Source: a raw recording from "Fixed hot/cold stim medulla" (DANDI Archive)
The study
Live larval zebrafish were imaged by two-photon microscopy while the water flowing past them was warmed and cooled, to ask how neurons of the medulla represent hot and cold. Optical planes through the hindbrain were recorded one after another, each during its own run of the same temperature sequence.

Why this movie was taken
It is one plane (index 13) of that series, from fish 95, 6 days post fertilisation, nac -/-; Elavl3-H2B:GCaMP6s; it was not chosen for its content. The single grey panel shows H2B:GCaMP6s in neuronal nuclei (each small spot is a nucleus, brighter when its neuron is active). The plane is aimed at the medulla but may include neighbouring regions. 171 frames, each a 6.3 s average, cover 0-1068 s; pixels 0.893 µm. Approximate water temperature: 24.7 °C at start; cools to 19.2 (30-80 s); warms to 24.8 (by 107 s), then in steps to about 33 (141-216 s); cools to 19.1 (319-418 s); warms to 24.8 (501-546 s) and 32 (630-660 s); cools to 25.6 (731-813 s) and 18.8 (870-927 s); warms to 28.6 (972-1011 s); cools to 25.3 (by 1052 s); warms again from 1058 s. Smoothed 1.3 px; fixed contrast; no motion or bleaching correction, so focal drift can mimic brightness changes; averaging hides fast events; orientation may be rotated or mirrored.

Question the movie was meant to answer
Does the fluorescence of nuclei in this plane change with water temperature, and if so, where and when?

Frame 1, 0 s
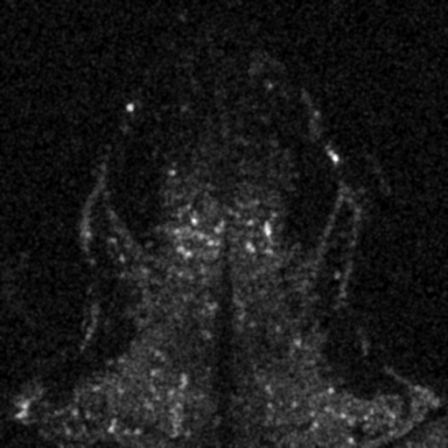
This plane cuts through the hindbrain of a 6-day-old larva, where paired populations of neurons lie on either side of the dark midline. The tissue is probably medulla, narrowing toward the spinal cord at one end and broadening toward the anterior hindbrain at the other; another plane of this fish shows what looks like midbrain beyond the broad end, which supports that orientation. The thin strands flanking it lie outside the brain. They are not identified, but they carry bright beads, and Elavl3 drives expression in neurons, so some beads may be nuclei of cranial ganglion cells around the ear.

In other larval zebrafish work, temperature signals are transformed in the brain into responses to heating, cooling or absolute temperature, some of them in the hindbrain, and help set swimming (PMC10310322). The afferents are probably trigeminal and other somatosensory neurons, partly using TRP-family channels. H2B:GCaMP6s reports the calcium that enters the nucleus after spiking. It rises and decays over seconds, so it follows sustained firing better than single spikes. The alternating cooling and warming asks which nuclei follow cold, heat, or the change itself, and whether they do so on every repeat.

The water is now at 24.7 °C, before the first cooling. Most neurons have dim nuclei, while a cluster on both sides of the midline and scattered nuclei in the broad end are brighter. These could be tonically active, or simply express more indicator; one frame cannot separate the two, nor show any temperature response. This is the baseline.

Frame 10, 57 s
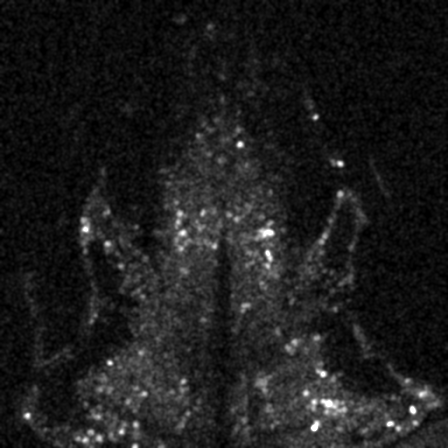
Neurons in the broad end of the hindbrain may be starting to respond to cooling. After the water begins to cool at 30 s, groups of nuclei near the outer edge brighten on both sides, some by 38 s, and a tight cluster on one side intensifies by 50-57 s. The medial cluster as a whole begins to rise only at about 57 s, when the water has reached about 22 °C. This gradual build-up fits sustained, cold-driven firing, with calcium accumulating in the nucleus, probably relayed from somatosensory afferents.

Not all of the difference from baseline is activity. By 13 s, before any cooling, the tissue outline and set of visible nuclei had already changed, so the fish or focus shifted to a slightly different depth. The bright nuclei beside the midline and the one toward the narrow end appeared then, so their appearance is not a cold response. The outline is steadier from 19 to 57 s, though it still drifts slowly. A flanking strand also brightens by 57 s, but its beads may be labelled neurons, so that is not by itself a sign of drift. The 13-25 s period is therefore the better baseline. Cold-driven nuclei should dim when the water rewarms after 80 s and brighten at the next cooling.

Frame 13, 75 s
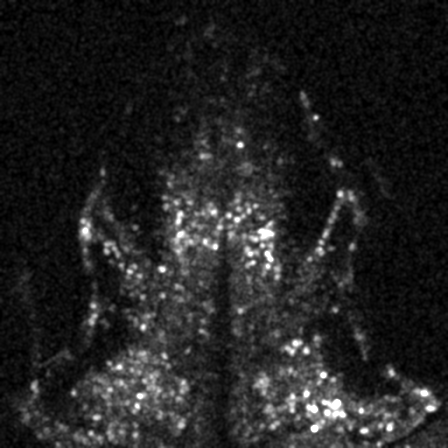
Deepening cold recruits neurons across the hindbrain. As the water falls from about 22 to about 20 °C, nuclei on both sides of the midline brighten at 63, 69 and 75 s, in the medial cluster and in both halves of the broad end, and the number of clearly bright nuclei nearly doubles from 57 to 75 s. Nuclei that were already bright gain more, and new ones appear next to them, as expected if cold drives more neurons to fire and their nuclear calcium accumulates.

A depth shift contributes. By 75 s the flanking strands have changed shape, and some nuclei at the outer edge have faded or disappeared while others have appeared. Part of the diffuse haze in the broad end may therefore have resolved into separate nuclei by refocusing rather than firing. Beads in the flanking strands brighten as strongly as the hindbrain nuclei, so they may belong to neurons that respond too. The lone nucleus toward the narrow end stays in place, so there was little sideways movement.

The outer-edge group on one side, which I read as possibly cold-driven, has dimmed while cooling continues, weakening that reading; the tight cluster opposite remains bright and is still a candidate.

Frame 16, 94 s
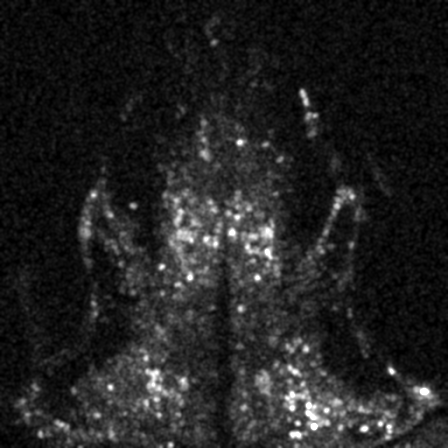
The hindbrain as a whole does not lose its cold-phase signal in the first 14 s of rewarming. The medial cluster stays at its peak brightness through 94 s, although the water is already back near 22 °C. Lingering firing, a fresh response to warming, and the slow clearance of nuclear calcium could all hold it up. Which nuclei are bright does change: the tight cluster in the broad end, the remaining cold candidate, keeps its brightness at 82 s but breaks up by 88 s, a smaller group nearer the narrow end dims through 94 s, and only about three in five of the nuclei bright at 75 s are still bright in the same place.

Other neurons brighten as the water warms: a patch in the opposite half of the broad end from 88 s, and by 94 s one nucleus on each side of the midline, in nearly matching positions. They could be responding to warming, or to relief from cold.

Focus remains a serious rival for this exchange of nuclei. The flanking strands again change brightness and shape, and new nuclei appear beside the fading cluster rather than that cluster simply dimming in place. Cold tuning is still only possible; the next cooling must bring these same nuclei back.

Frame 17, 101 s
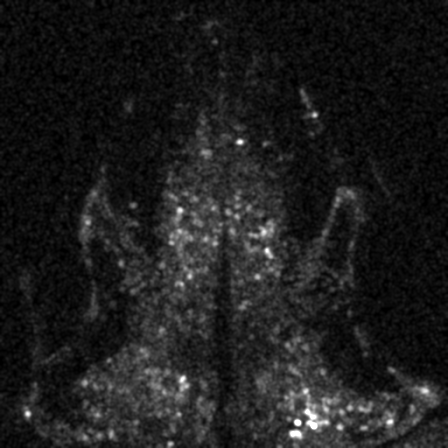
Many hindbrain neurons lose nuclear signal together as the water nears its starting temperature. Within one 6 s step the medial cluster loses about a third of its brightness on both sides, and nuclei dim across much of the broad end. A shared fall in firing as the cold ends would do this, because H2B:GCaMP6s clears over seconds. The hindbrain outline changes no more in this step than in most others, so depth need not be the main cause, although faint tissue texture emerging lateral to the cluster on one side shows that some shift occurs. The flanking strands dim too; if their beads are ganglion neurons, that is no argument against activity.

The matched pair beside the midline fades while warming continues, so sustained warm-driven firing is now less likely; a brief response to relief from cold remains possible. A compact patch in one half of the broad end also fades, while a few nuclei near the opposite edge stay bright, as does the lone nucleus toward the narrow end. These survivors show that the dimming is uneven, but not that they encode temperature.

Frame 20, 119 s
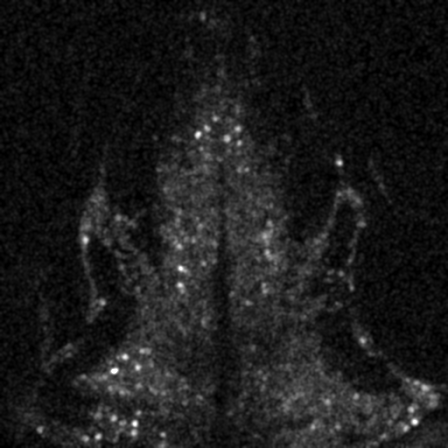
The plane is most likely still sliding to a new depth, because its pattern of active nuclei is remade while the water settles at 24.8 °C. Toward the narrow end, nuclei appear one or two at a time from 107 s, forming a small group on both sides of the midline by 119 s. The hindbrain outline widens there and the midline becomes traceable further, and the flanking strands change too, so these neurons have probably entered focus rather than started firing together. The lone nucleus I used as a landmark there fades among them.

In the broad end, the bright edge group that survived rewarming dims at 107 s and is almost gone by 113 s, while other nuclei emerge in the opposite half by 119 s. A response to the warming itself, ending as the temperature levels off, could explain the loss, but drift explains both halves. Two nuclei on one side of the medial cluster stay bright through 113-119 s, but holding steady at constant temperature does not show tuning.

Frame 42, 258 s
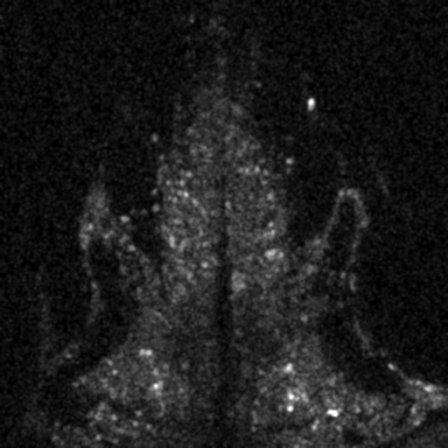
Heat brings no sustained, widespread activation of hindbrain neurons, but a broad population brightens in brief bursts. At 138-144 s nuclei in the medial cluster on both sides, in part of the broad end and in the flanking strands brighten together; a compact patch beside the midline joins at 144 s. This starts just before the second warming begins at about 141 s, so warming did not trigger it. It is gone by 151 s while warming continues. A similar burst, with the same midline patch, lasts a single 6 s step at 207 s, during the next rise. Bilateral, short and imperfectly tied to temperature, these bursts fit firing around swim attempts; swim-start neurons are known from the medial hindbrain (PMC10310322). A brief movement that changes depth would also fit, because the outline shifts at the same moments. The tail was not recorded.

Between bursts most nuclei stay dim at about 28-33 °C. The midline patch, hindbrain-edge nuclei and parts of the medial cluster reappear more weakly at 251-258 s at steady heat. A spot by one flanking strand is missing at 144 and 258 s but visible at 163-188 s, so drift is partly back-and-forth.

Smaller broad-end groups brighten at different times, some around 188 s, others on the opposite side by 232-251 s, so none tracks heat consistently. A spot outside the brain also brightens by 258 s, but its identity is unclear.

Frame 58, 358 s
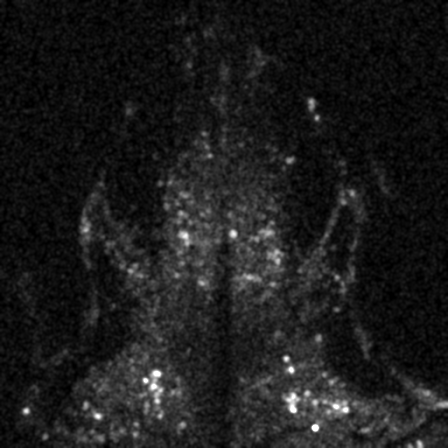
Cooling from about 32 °C begins at 319 s, but the medial cluster as a whole hardly brightens while the water is still above about 27 °C. Some neurons may be responding, yet much of the new pattern at 358 s probably reflects another depth shift. During the preceding heat, broad-end nuclei in one half brighten at 276-289 s without a temperature step, and the patch in the medial cluster that had reappeared at 258 s is lost by 276 s. Ongoing circuit activity or drift, rather than a fixed heat code, would explain both.

After cooling starts, a small ring of medial-cluster nuclei stands out on one side at 327-339 s. By 358 s it has given way to fewer, brighter nuclei, including one beside the midline, and a broad-end group on the same side intensifies. The tissue toward the narrow end fades and the flanking strands change shape at the same time, as refocusing predicts. A compact group in the opposite broad end stays bright in both heat and cooling, so it is more likely tonically active or high-expressing than temperature-tuned.

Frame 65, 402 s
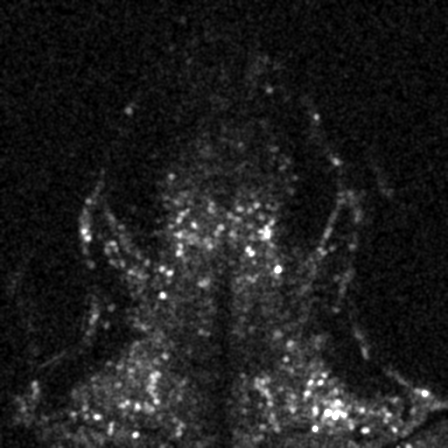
Deepening cold recruits hindbrain neurons again, as in the first cooling. As the water falls from about 27 to 21 °C, bright nuclei in the field increase from about 100 to about 165, and roughly half of the nuclei that were bright at 75-82 s are bright again in the same places, well above the one in five expected by chance. Two bright nuclei appear at 371 s, one lateral to the medial cluster on each side, and hold in place through 402 s; by 377-390 s another pair joins beside one of them. The broad-end edge group on one side builds from 371 s to 396 s, and many medial-cluster nuclei stand out by 390 s. Sustained signals that accumulate while the water keeps cooling would fit cold-driven firing.

The depth is also changing: tissue toward the narrow end fades, nuclei sharpen in the flanking strands, and the bright nucleus beside the midline is lost among others. Cooling itself may shift the fish or focus, returning the same cells to view, so repetition supports cold tuning without proving it.

The compact broad-end group I called tonic dims gradually, so that reading is weaker; it may be leaving focus or firing less in cold.

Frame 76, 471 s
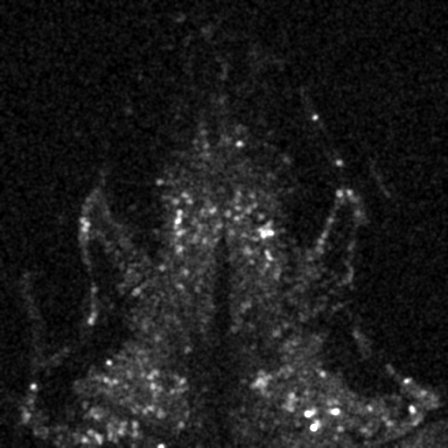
Hindbrain activity peaks as the water reaches its coldest and then fades although the cold is held. The medial cluster and both halves of the broad end are brightest at about 421 s, just as the fall to 19.1 °C ends, and the brightest medial nuclei lose over a third of their signal by 452 s. About three in five of the nuclei bright in the first cold are bright again in place at the peak. These neurons cannot be simple sustained reporters of absolute cold; a cold response that adapts, or one driven by falling temperature, would fade like this. An indicator that merely glowed brighter in cold water would not.

The bright nuclei lateral to the medial cluster stay strong on both sides through 415-427 s, fall sharply by 440 s and are almost gone by 459 s. Drift contributes: the outline moves back during the hold, the midline sharpens, and one flanking strand loses nuclei. The lateral nuclei may partly have left focus.

A compact group in the medial cluster stays bright throughout. It was also bright at 25-57 s, before the first cold deepened, so it is more likely tonic or high-expressing than cold-driven. The broad-end edge group shrinks to a few nuclei.

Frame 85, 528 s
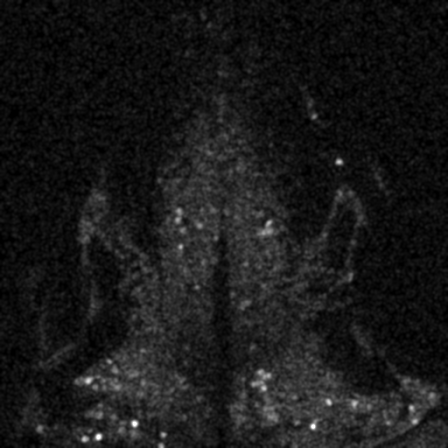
Medial-cluster neurons finish losing the nuclear calcium signal that cold had raised. Most of the fall happened during the hold, before warming starts at about 501 s, so warming completes a decline that adaptation had begun. The compact group on one side and the row opposite remain bright through 503 s, weaken by 515 s and are faint by 528 s. Medial nuclei also dimmed during the first rewarming, and the compact group occupies the same place among its neighbours as it did then.

Loss of cold drive would explain this late dimming, but not well for the compact group, which was also bright at 25 °C before the first cooling. A depth change is the better explanation for it: by 528 s, nuclei toward the narrow end are lost, the outline widens there, and the flanking strands lose most of their bright spots, as they did in the first rewarming. Temperature may be moving the tissue reproducibly.

The dimming is not uniform: a broad-end group beside the midline stays bright, changing only its outline, and is probably tonically active or high-expressing. Edge nuclei opposite it brighten before warming, so warming did not trigger them.

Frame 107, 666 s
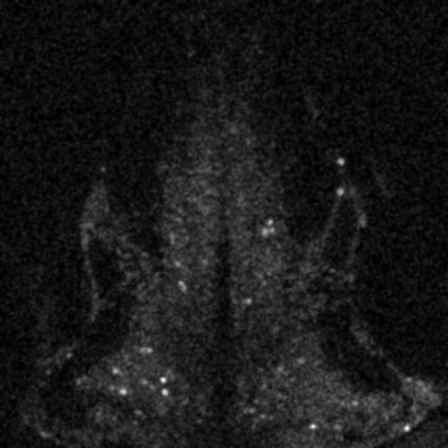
The main change in this interval comes without a temperature step. At 565-572 s, with water steady near 25 °C, neurons on both sides of the medial cluster and parts of the broad end brighten together, along with a compact group of cells in one flanking strand. All are dim again by 578 s. A burst this short and bilateral, shared with cells outside the brain, resembles those at 138-144 and 207 s and fits firing around a swim attempt; a brief movement that changes depth could add to it. A weaker one occurs at 641-647 s during warming. The cells in the strand are probably ganglion neurons, so the strands are not a safe non-neural reference.

Several medial nuclei stand out more lastingly at 597-622 s. After warming to 32 °C most are faint by 666 s, leaving a tight trio on one side, so reduced firing in heat is possible. Depth also moves: a bright spot by one strand is clear at 528, 597, 622 and 666 s, but weak or missing at 553, 572 and 641 s.

A short row near the narrow end, beside the midline, brightens from 597 to 635 s at constant temperature, then fades as the water warms. In one broad-end half, a pair brightens by 641-647 s, possibly heat-driven. The midline-side group I called tonic is gone by 553 s and only faintly suggested later, so it probably moves through focus.

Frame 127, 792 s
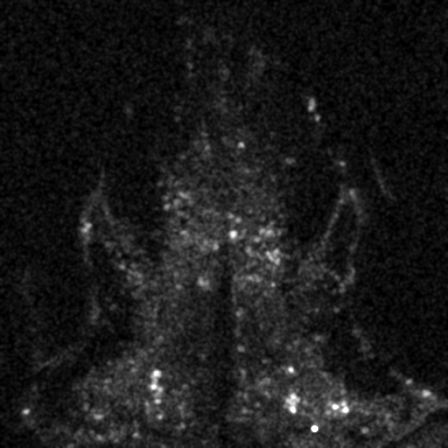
Cooling from 32 °C is accompanied by only a modest brightening of medial-cluster neurons while the water stays warm. Nuclei on one side of the cluster already stand out at 729 s, just before cooling starts. More join through 748-773 s, and by 792 s both sides and a nucleus at the midline are brighter, yet their peak signal is less than half of what it was at the coldest points, and the number of bright nuclei across the field barely grows. If this is activity it would follow falling temperature rather than absolute cold, but it is weak.

The tissue is refocusing over the same period, and that may account for much of the change: by 792 s the flanking strands have thinned, the midline is obscured within the cluster, and separate nuclei emerge from haze toward the narrow end, as in earlier coolings.

In one broad-end half, an edge group builds from 685 to 710 s at steady heat, and bright groups persist there through cooling, so cooling did not trigger them and simple heat coding is unlikely. In the opposite half, the two nuclei I called possibly heat-driven fade by 710 s while the water stays hot, weakening that reading; a row beside the midline appears later.

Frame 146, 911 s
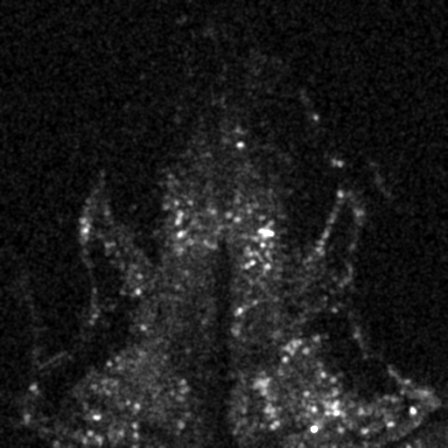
Deep cold, rather than falling temperature as such, now looks like the stronger drive on hindbrain neurons. While the water cooled to 25.6 °C the medial nuclei brightened only modestly, peaking at about 810 s, and they dim through 835-854 s during the hold. After cooling resumes at 870 s they stay dim at first, then brighten on both sides from 892 to 911 s, once the water is below about 22-23 °C. The earlier coolings also gave their steep rise near that temperature. The two falls here are of similar speed, so a pure rate signal should have given similar responses. A cold-gated drive fits better, though adaptation was seen in the last cold hold and a smaller rate component may exist.

At 873-911 s the flanking strands keep their shape while a bright medial spot, an arc beside the midline and two broad-end groups intensify in place, as nuclear calcium build-up predicts. The flanking strands brighten as well; their beads may be neurons, though some refocusing cannot be excluded.

From 792 to 854 s drift is harder to exclude: a bright row in one broad-end half disappears and haze replaces separate nuclei. The bright medial spot is also visible at 829-867 s near 25 °C, and one broad-end nucleus stays bright throughout, so neither is simply cold-driven.

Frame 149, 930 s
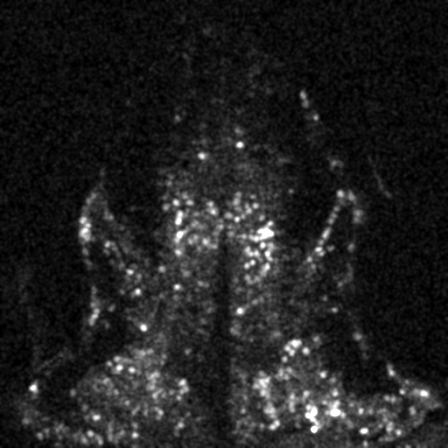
Hindbrain neurons keep building up nuclear calcium as the water completes its fall to 18.8 °C, and many of them are the same cells as before. By 930 s, nearly three quarters of the nuclei that were bright in the first cold are bright again in the same places, about three times the chance overlap, and the overall pattern of bright nuclei matches 75 s more closely than neighbouring frames usually match each other. On one side of the medial cluster, the bright spot persists while nuclei around it strengthen in place from 917 to 930 s; the opposite side and the nuclei flanking the midline fill in more gradually. Progressive recruitment, or continued firing with slow H2B:GCaMP6s accumulation, would give this.

The tissue has returned to a similar depth as well, so refocusing may add to the gain. In one broad-end half, haze resolves into separate nuclei by 924-930 s, another nucleus appears near the lone one toward the narrow end, and beads in the flanking strands brighten. The arc beside the midline does not keep rising, and an outer broad-end nucleus fades, so the change is not a uniform gain.

During the hold, adapting nuclei should fade and sustained cold-driven ones persist, if depth stays steady.

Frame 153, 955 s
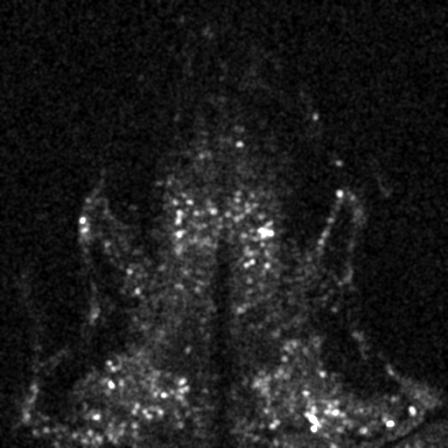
Most medial-cluster neurons adapt while the water is held at 18.8 °C. Their signal stays near its peak until 942 s, then falls by about a quarter through 949-955 s: many nuclei on one side, and some opposite, dim in place while the cold is unchanged. A cold response that adapts, or input driven by falling temperature, would give this delayed loss as nuclear calcium clears. The previous cold hold showed the same peak and fading.

The bright spot on one side keeps its brightness to 955 s, and a compact group in this place also outlasted its neighbours in the previous hold. It was already bright at 829-873 s near 25 °C, so its persistence marks a tonic or strongly expressing group rather than sustained cold drive.

Depth still limits this reading: beads in the flanking strands dim too, which may be neural or focal, and two lateral nuclei weaken at 949 s but partly return at 955 s. A lateral nucleus near them peaks at 942 s and falls within 6 s, so it may have crossed focus or fired briefly. The nucleus in the midline arc and a ring-like broad-end group also fade, while a few opposite broad-end nuclei brighten at 949 s.

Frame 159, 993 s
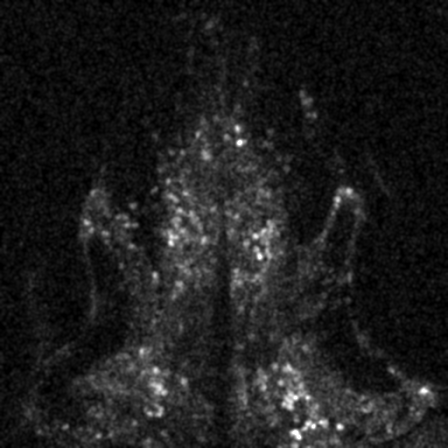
Rewarming first continues the fading of the cold pattern, then brings a brief bilateral brightening. Up to 980 s hindbrain nuclei largely keep their places while dimming. At 986-993 s, as the water rises through about 20-23 °C, different nuclei fill both sides of the medial cluster and others appear toward the narrow end and in parts of the broad end. Coming at the same stage as the bright pattern of 94 s, this could be a response to rapid warming or to relief from cold, or firing around a swim attempt, as the earlier short bursts suggested.

The tissue moves at the same time: the flanking strands change shape and the outline returns toward that of 94 s. Some newcomers may simply have entered focus, and they have no baseline at this depth.

The persistent medial spot stays bright through the hold and the first seconds of warming (974 s), dims slightly by 980 s, and is replaced by different nuclei by 986-993 s. Because it was also bright near 25 °C before this cooling, its loss is better explained by the depth change than by warming. In one broad-end half, many nuclei dim by 967-974 s, before appreciable warming, so heat did not start that loss. A lateral nucleus near the medial cluster brightens at 961 s and then declines, again without a temperature step at its onset.

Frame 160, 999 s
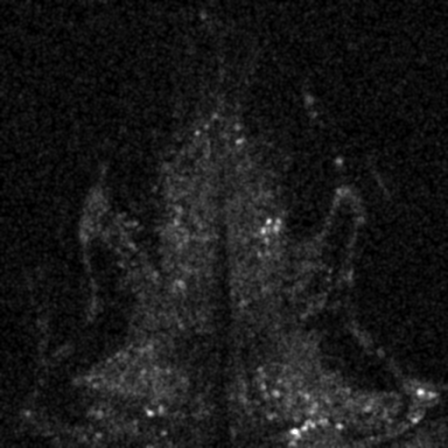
The brief brightening ends: most medial-cluster neurons lose their nuclear signal in a single 6 s step, on both sides of the midline, while the water is still warming. An abrupt stop in firing and a move to another depth probably combine. Earlier short bursts also ended within one step, yet the outline changes sharply now, separate nuclei in the broad end give way to haze, and the bright medial spot that was seen near 25 °C as well as in the cold is gone. Beads on the flanking strands dim too, and a spot appears beside one strand, perhaps the depth landmark seen at 528-666 s. The first rewarming brought a similar loss at 101-107 s, so the sequence repeats with temperature.

The newcomers I considered possibly warm-driven mostly vanish while warming continues, which rules out sustained warm firing at this depth but not a transient response. A tight group of about four nuclei at the lateral edge of the cluster on one side is bright now, partly where nuclei were bright before; these could be warm-responsive or newly in focus. A beaded arc in one broad-end half and a pair opposite persist, so the loss is selective.

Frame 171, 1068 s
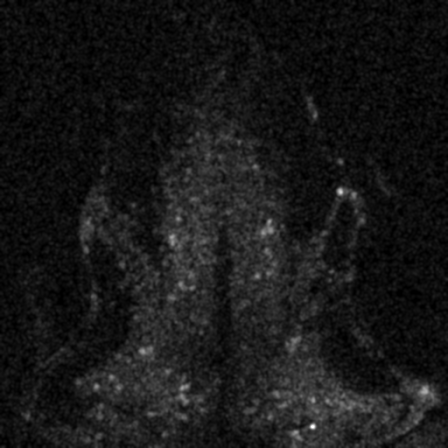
Mild cooling produces no broad response: the medial cluster stays dim on both sides while the water falls from 28.6 to 25.3 °C, as expected if the strong cold response begins only below about 22-23 °C. A short row of nuclei beside the midline near the narrow end brightens nearly in place through 1024-1043 s, then fades by 1055 s. A row at the same place brightened at 597-635 s with water steady near 25 °C, and nuclei there were also bright at 107-138 s, so cooling is not required. These neurons may be spontaneously active, or in focus only at depths reached near this temperature. A medial pair on the same side peaks at 1024-1030 s.

The tight four-nucleus group dims by 1011 s, before warming ends, and partly returns by 1055 s, before warming resumes, so warm tuning is unlikely. Broad-end nuclei change at every stage, and by 1068 s the row is gone and the flanking strands differ, suggesting refocusing.

Overall, the same nuclei brighten each time the water becomes cold and fade while it stays cold. Tissue movement recurs with temperature as well, so the tuning of single neurons is less certain than that of the population.

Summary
In other larval zebrafish work, hindbrain circuits carry signals about temperature and its rate of change alongside swim commands (PMC10310322). Here, neurons throughout the plane raised nuclear calcium each time the water became cold. Bright nuclei rose from about 117 to 215 between 57 and 75 s, to about 200 by 415-421 s, and from about 50 to 200 between 867 and 942 s, in the medial cluster and both halves of the broad end. The steep rise came each time below about 22-23 °C; cooling from 32 to 25.6 °C, at a similar speed, gave only a modest one. The signal faded while cold was held (421-471 s, 942-974 s), as an adapting cold response would. Heat to 33 °C brought no lasting broad activation. Short bilateral bursts at 138-144, 207, 565-572 and 986-993 s, and a weaker one at 641-647 s, were only loosely tied to temperature and may accompany swim attempts.

The tissue also moved with temperature: its outline shifts during cooling, moves back on warming and partly relaxes during holds, so the sampled neurons changed along with the stimulus.

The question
Yes, for cold. About four in five of the nuclei bright at 924-942 s were bright in place at 75-82 s and two thirds at 421 s, against about one in four by chance. The same three surges occur in three other planes of this fish and in another fish, at different depths, so focal drift cannot be the main cause. At 854-873 s, with an outline near that of the later cold, few nuclei were bright. Fading at constant cold argues against a direct effect of temperature on the indicator. Depth shifts still decide which cells are seen, and cold can slow calcium clearance, so single-cell tuning is less certain than the population response. A smaller response to falling temperature itself is possible. No nucleus shows reliable heat tuning, and none can be called unresponsive.

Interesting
1. The response is cold-gated yet adapting: it needs temperatures below about 22-23 °C but fades within tens of seconds there. The compact medial group that outlasts it is also bright near 25 °C (25-57 s, 829-867 s), so it is probably tonic or high-expressing, not a sustained cold sensor. Confidence: moderate. Test: volumetric imaging with an activity-independent nuclear marker, varying cooling rate, depth of cold and hold length.

2. Brief bursts engage the medial hindbrain on both sides and, at 565-572 s, cells in a flanking strand, probably ganglion neurons. Two other planes of this fish burst at about 998 s, during the same rewarming, and another fish burst at steady temperature. Confidence: moderate that they are neural, low that they are motor. Test: tail or motor-nerve recording.

3. Tissue position returns to similar states with temperature, moving most while temperature changes. Thermal expansion of the mount, or changed muscle tone or circulation, could cause this. Confidence: moderate for the movement, low for its cause. Test: track beads in the agarose, and compare paralysed and fixed fish.

